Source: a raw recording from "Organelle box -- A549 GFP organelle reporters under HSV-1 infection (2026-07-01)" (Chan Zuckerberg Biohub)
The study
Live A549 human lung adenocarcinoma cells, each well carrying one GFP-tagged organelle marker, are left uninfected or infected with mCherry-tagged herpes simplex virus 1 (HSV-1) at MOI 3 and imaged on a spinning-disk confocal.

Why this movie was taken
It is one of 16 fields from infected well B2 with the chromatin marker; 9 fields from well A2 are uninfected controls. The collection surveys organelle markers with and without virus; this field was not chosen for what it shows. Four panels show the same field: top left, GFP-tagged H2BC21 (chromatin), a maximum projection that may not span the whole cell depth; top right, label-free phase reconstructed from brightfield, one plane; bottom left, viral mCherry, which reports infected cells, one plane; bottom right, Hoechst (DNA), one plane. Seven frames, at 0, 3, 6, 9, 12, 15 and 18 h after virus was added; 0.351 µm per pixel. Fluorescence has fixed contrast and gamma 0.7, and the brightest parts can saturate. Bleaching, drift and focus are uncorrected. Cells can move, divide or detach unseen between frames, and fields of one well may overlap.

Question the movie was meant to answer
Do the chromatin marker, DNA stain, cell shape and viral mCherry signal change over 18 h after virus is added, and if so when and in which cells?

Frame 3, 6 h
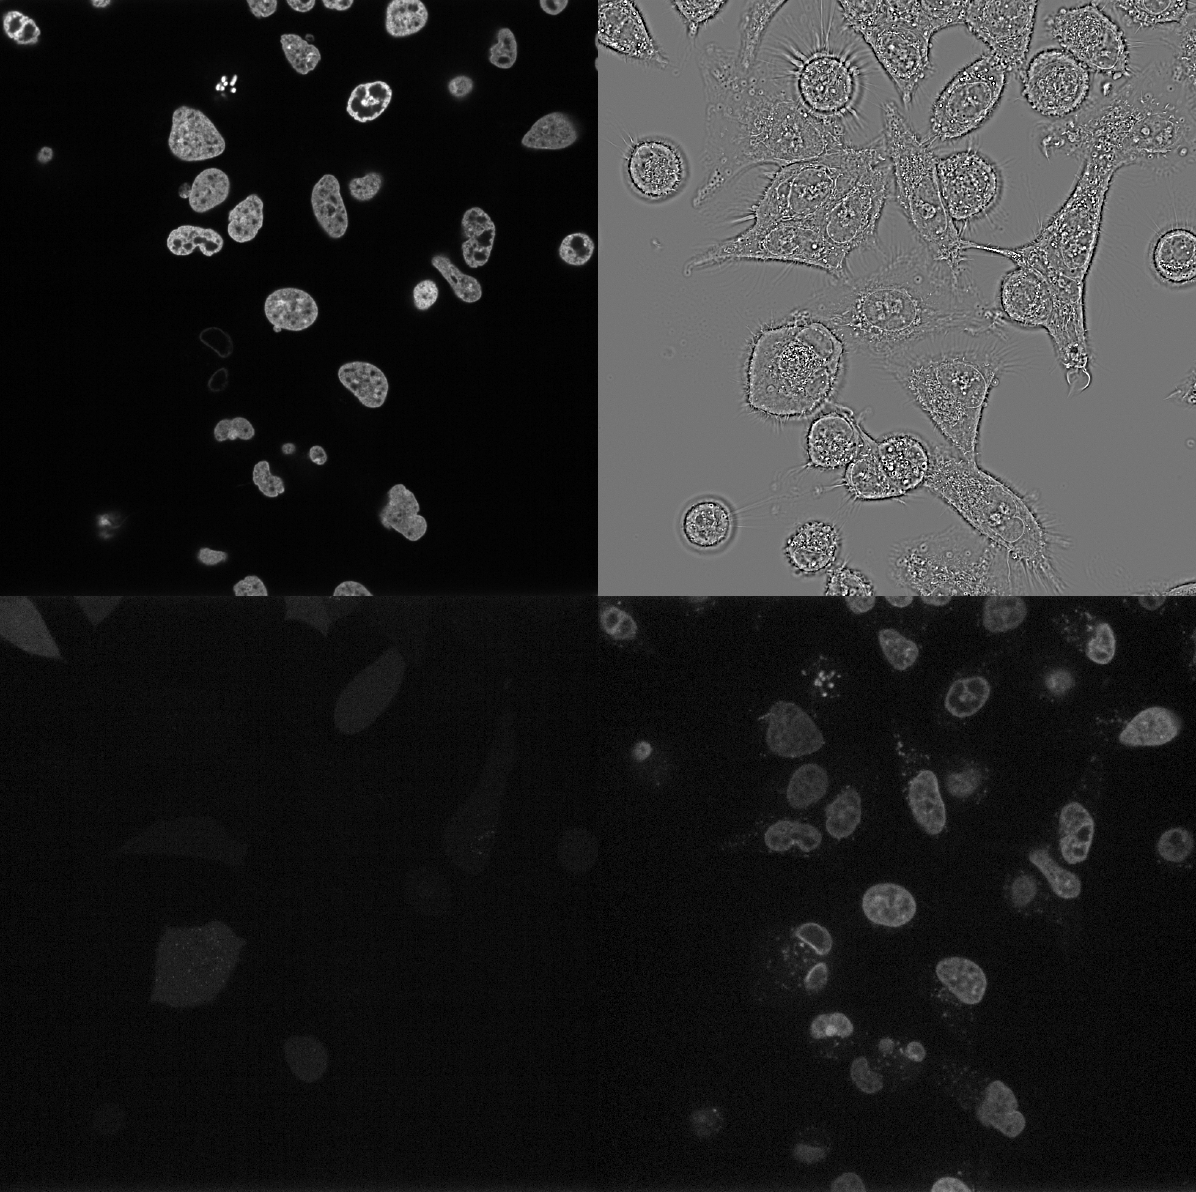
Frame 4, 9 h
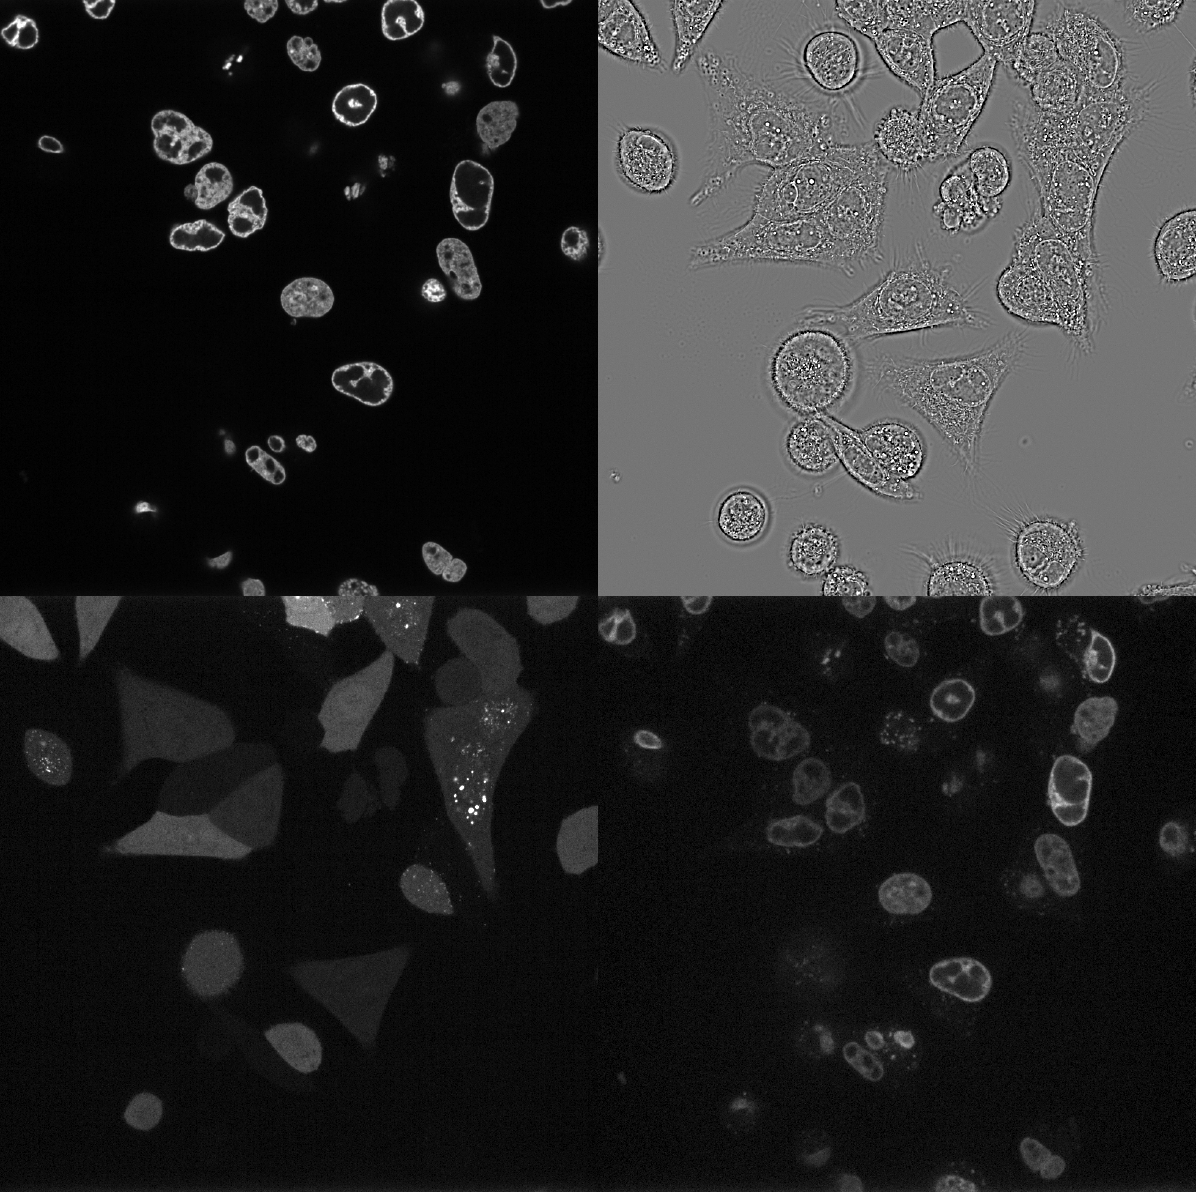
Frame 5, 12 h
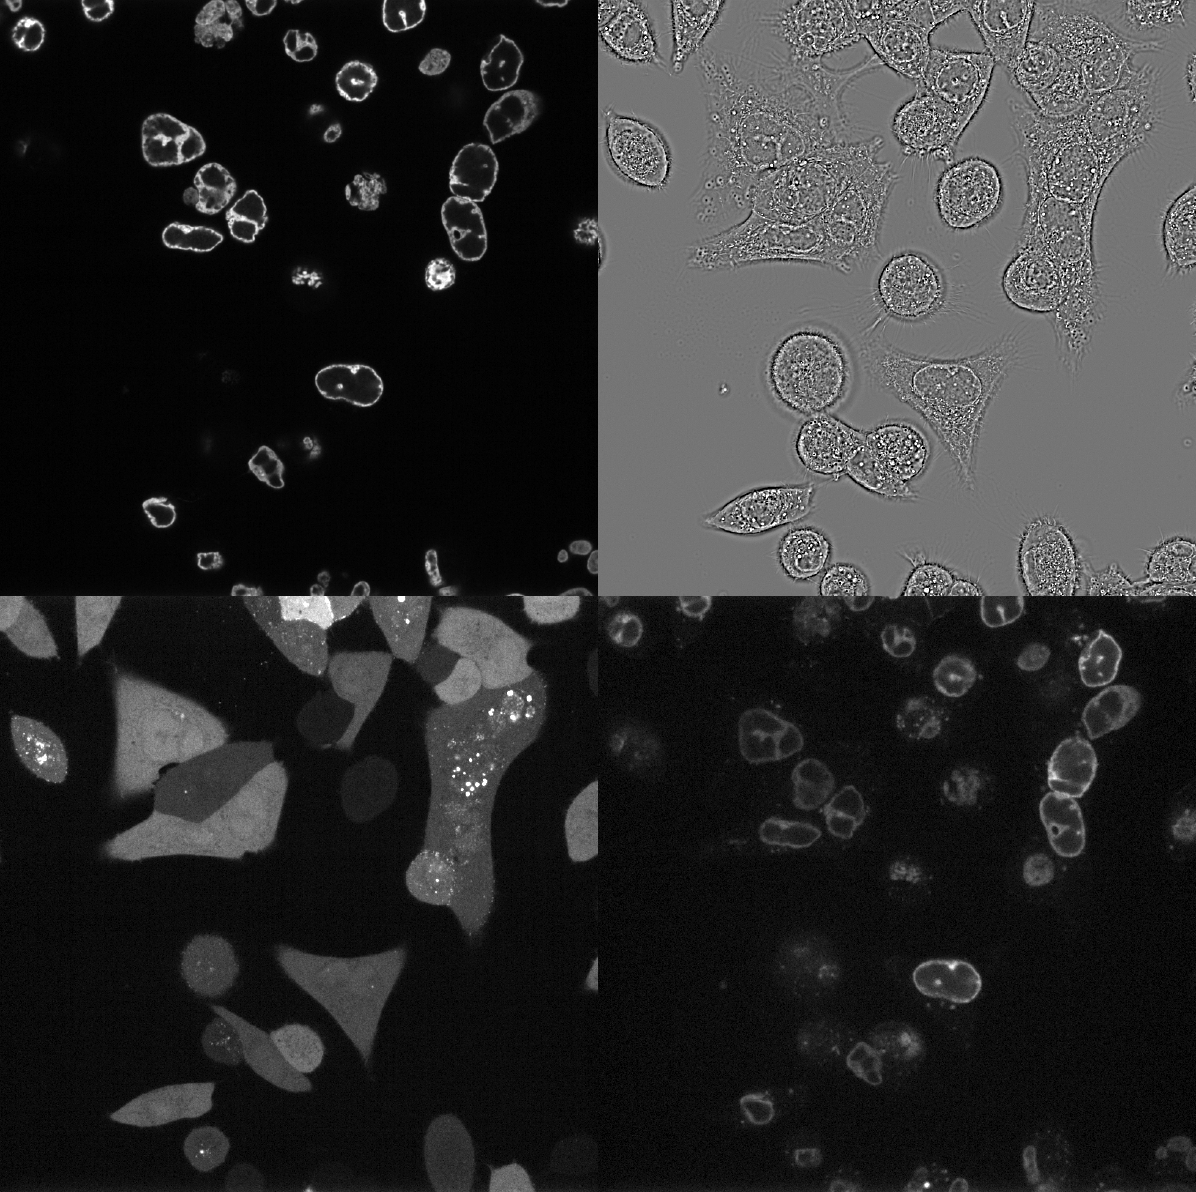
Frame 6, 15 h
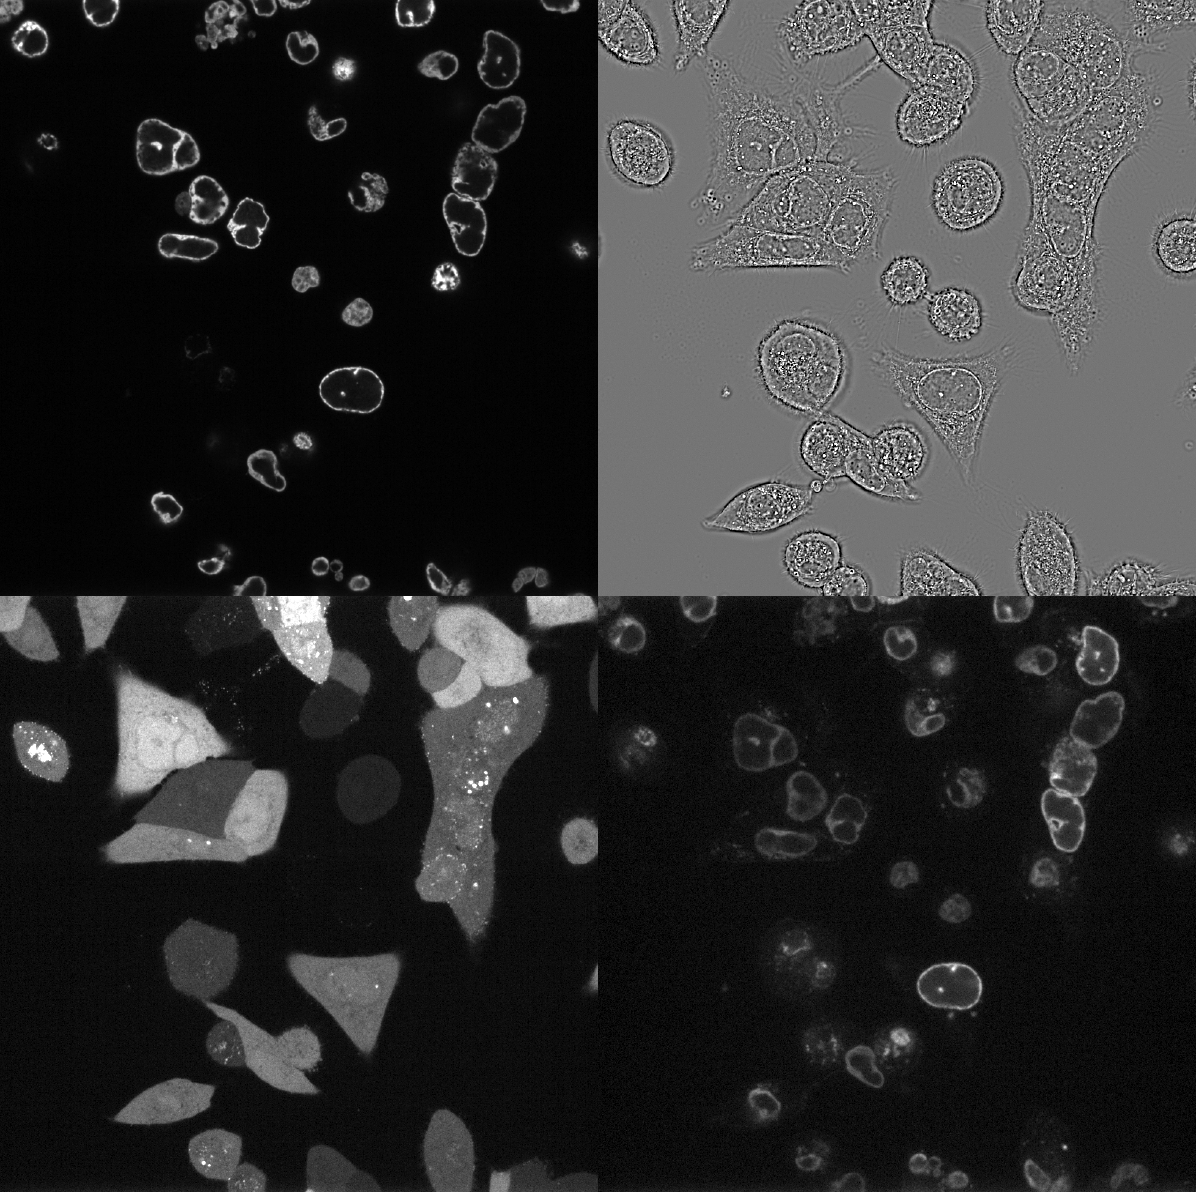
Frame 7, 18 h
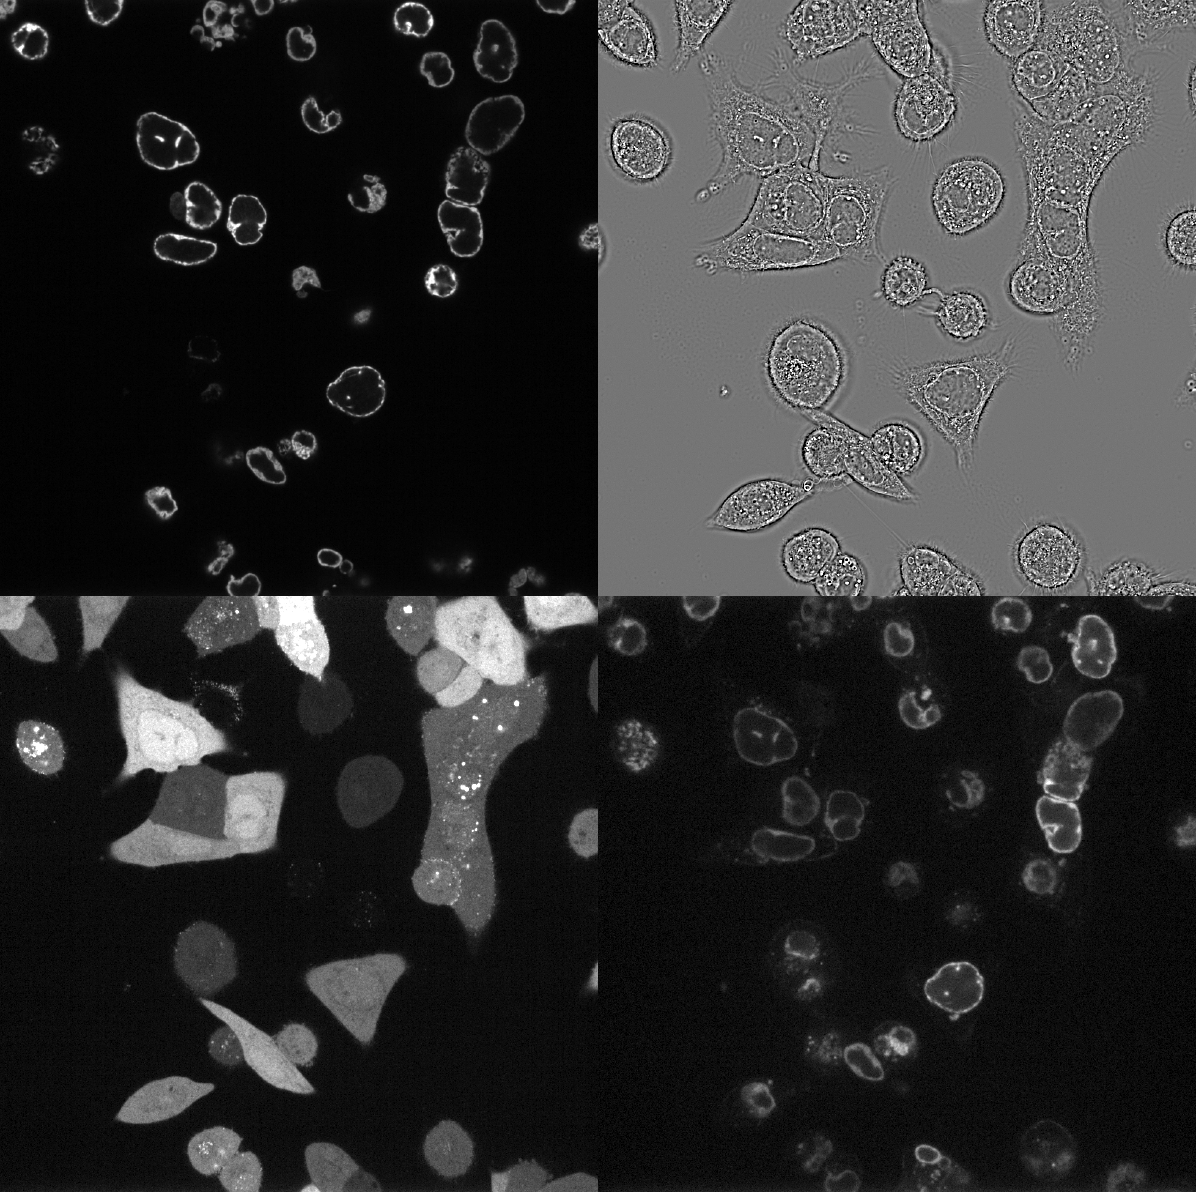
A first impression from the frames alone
The first cells to show mCherry are not the brightest later: early rounded expressors level off and later spread or spindle cells overtake them. Seen in frames: the large weakly tagged cell is among the clearest mCherry-positive cells at 6 h, but looks nearly flat from 9 to 18 h. The round cell beside the spindle cell is clearly brighter than the spindle at 9 h, then barely gains, while the spindle is brighter by 18 h. In the cluster, the right cell is dimmer than its lower neighbour at 9 h, matches it at 12 h and exceeds it from 15 h. That crossing explains the transient match at 12 h without fusion. Rounding should if anything raise single-plane brightness, so thickness does not easily explain the plateau in round cells. Inference: early rounding may mark a host shutdown (translation arrest, stress or early death) or a limited infection, so onset time and final output may be separate traits.

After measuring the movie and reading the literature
Viral glow at 6 hours misses final brightness
In each of 4 fields of one herpes-infected well, the tracked lung cell with the most viral mCherry at 6 hours was not the brightest at 18 hours (55 cells tracked); whether early rounding causes cells to level off was not settled.

Not run, because the data are not here: z-summed mCherry, a translation readout, finer time steps and independent wells. Cause is therefore untested.

Cells begin making viral mCherry at different times, and a head start at 6 h does not secure the highest level at 18 h. In 4 of 4 infected fields the tracked cell brightest at 6 h was not brightest at 18 h (ranks 9/12, 5/16, 12/13, 3/14). Across 55 hand-tracked cells the 6-18 h rank correlation is 0.05 (-0.22 to 0.30), while 15-18 h gives 0.97. It is 0.10 in the 27 cells visible at 6 h. Two results narrow this: field B_2_3 keeps rank (+0.56), and brightness at 9 h does predict 18 h (0.36 overall; 0.78 in those 27 cells).

The named crossings are real: spindle over round neighbour by 15 h, and right over lower cluster cell, matching near 12 h. The match is explained by crossing curves, without fusion. The described plateau holds for the large weak cell, the only one of 55 to fall >10% after 12 h, but not in concentration for its round companion, which rises 2.3-fold from 9 to 18 h.

Rounding as a cause cannot be decided. Compact cells are brighter early and end level with spread cells (417 vs 444, n=30, 25). But 7 of the 8 cells that level off are round, round cells rise less from 12 to 18 h (1.36 vs 1.69-fold, P=0.023), late round cells end lower than late spread cells (358 vs 451), and three of four isolated round cells measured in B_2_3 and B_2_9 had flat or falling total signal after 12 h. Early starters slow sooner (1.29 vs 1.82-fold), but only 5 of 26 are spread, so onset and shape are confounded. Shape was scored unblinded.

The large cell rounds with blebs and a chromatin ring by 3 h and shows two nuclear profiles by 6 h. Late cytopathic change or failed division could explain it; this is inference.

Could the imaging produce this? Partly. mCherry is one plane, so thin cells under-read and volume change alters concentration; gamma flattened the round cell's rise. GFP's maximum projection plays no role in these values. Five saturated cells do not drive it (rho -0.04 without them). Cells were hand-picked, from 4 of 16 fields.

No paper comes with the record. Ralph 2017 is nearest: onset is not always indicative of level, though correlated. Drayman 2017 reports stopping after division. Cohen and Kobiler report maintained rank in Vero cells, against this result. What is left as new is a small contrast from one A549 well.

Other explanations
1. Rounding marks a shutdown that caps mCherry (20%). For: cell E; 7 of 8 levelling cells round; 12-18 h rise 1.36 vs 1.69, P=0.023; late round cells lower. Against: round and spread cells end level overall (417 vs 444, P=0.68); round cell R more than doubles; early round and early spread rise alike (n=21, 5). Not excluded.
2. Division, or failed division, after onset stops expression, as published for HSV-1. For: E has one nuclear profile at 0-3 h and two at 6 h. Against: no metaphase seen in 3-h steps; two profiles could be lobing or fragmentation. About 20% for E alone; division was not counted in the other 54 cells.
3. Optical sampling or cell volume (20%). One plane under-reads thin spread cells early; spread cells may then contract. E's nuclei leave the Hoechst plane at 9-12 h. Against: LL and RT cross while both are spread; 15-18 h rho 0.97. Needs the z-summed data, not available.
4. Bleaching or display saturation (under 5%). 1 of 55 cells falls; excluding 5 saturated cells gives 6-18 h rho -0.04. Bleaching was not measured directly.
5. Noise or position error at 6 h. Many late cells' 6 h positions are guesses, as they are not yet visible. Against: rho 0.10 in the 27 cells visible at 6 h.

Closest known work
Nearest: PMC5671993 (opened; Ralph 2017): HSV-1 expressing mCherry from the CMV promoter, MOI 5, time-lapse. Onset varies by >3 h; 'the onset of expression is not always indicative of the levels of expression, there is a correlation between the two parameters' (Supplementary Figure 3, not seen). Same idea; differs by 10 h follow-up.
PMC5676043 (opened; Drayman 2017): HSV-1 CFP in H1299 lung cells; lag, slope and total measured separately; about 10% of cells slow or stop, largely explained by division after onset. 12 h window.
PMC5161387 (opened; Cohen & Kobiler 2016): Vero, MOI 10 and 100, up to 18 h; relative mCherry is MAINTAINED from 4 h and tracks the number of expressing genomes. This goes against the result here; MOI, cell type and optics differ.
PMC10901367 (opened): early reporter onset weakly predicts late reporter onset (R2 0.23 neurons, 0.22 Vero).
PMC6570482 (opened): variable timing and rate between cells. PMC12153267 (opened): late-protein heterogeneity and yield.
Not opened: PMC12011305, PMC10374626, PMC7326776.
Left as new: only that 6 h rank is lost by 18 h in 3 of 4 fields of one A549 well at MOI 3, in contrast to the Vero result.

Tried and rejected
Automatic watershed tracking merged neighbours (different 9 h cells mapped to one 18 h label) and was set aside; its 6-18 h rho (0.06) agrees with the hand tracks, while its 9 h circularity correlated negatively with absolute later gain (rho -0.44, P=0.0009), which goes against my reading that shape matters little, though mask shapes were faulty. Area-integrated totals failed where cells touch; in isolated round cells B_2_3 e and B_2_9 m and a the area shrank and the total stayed flat or fell after 12 h (647 to 551; 179 to 145; 856 to 677), which supports a plateau in some round cells; B_2_9 l kept rising (392 to 775). Fold change 9-18 h by shape was rejected because it depends on starting level. A check failed on a syntax error. Correction to my first draft: the bootstrap interval for 6-18 h rho is -0.22 to 0.30.

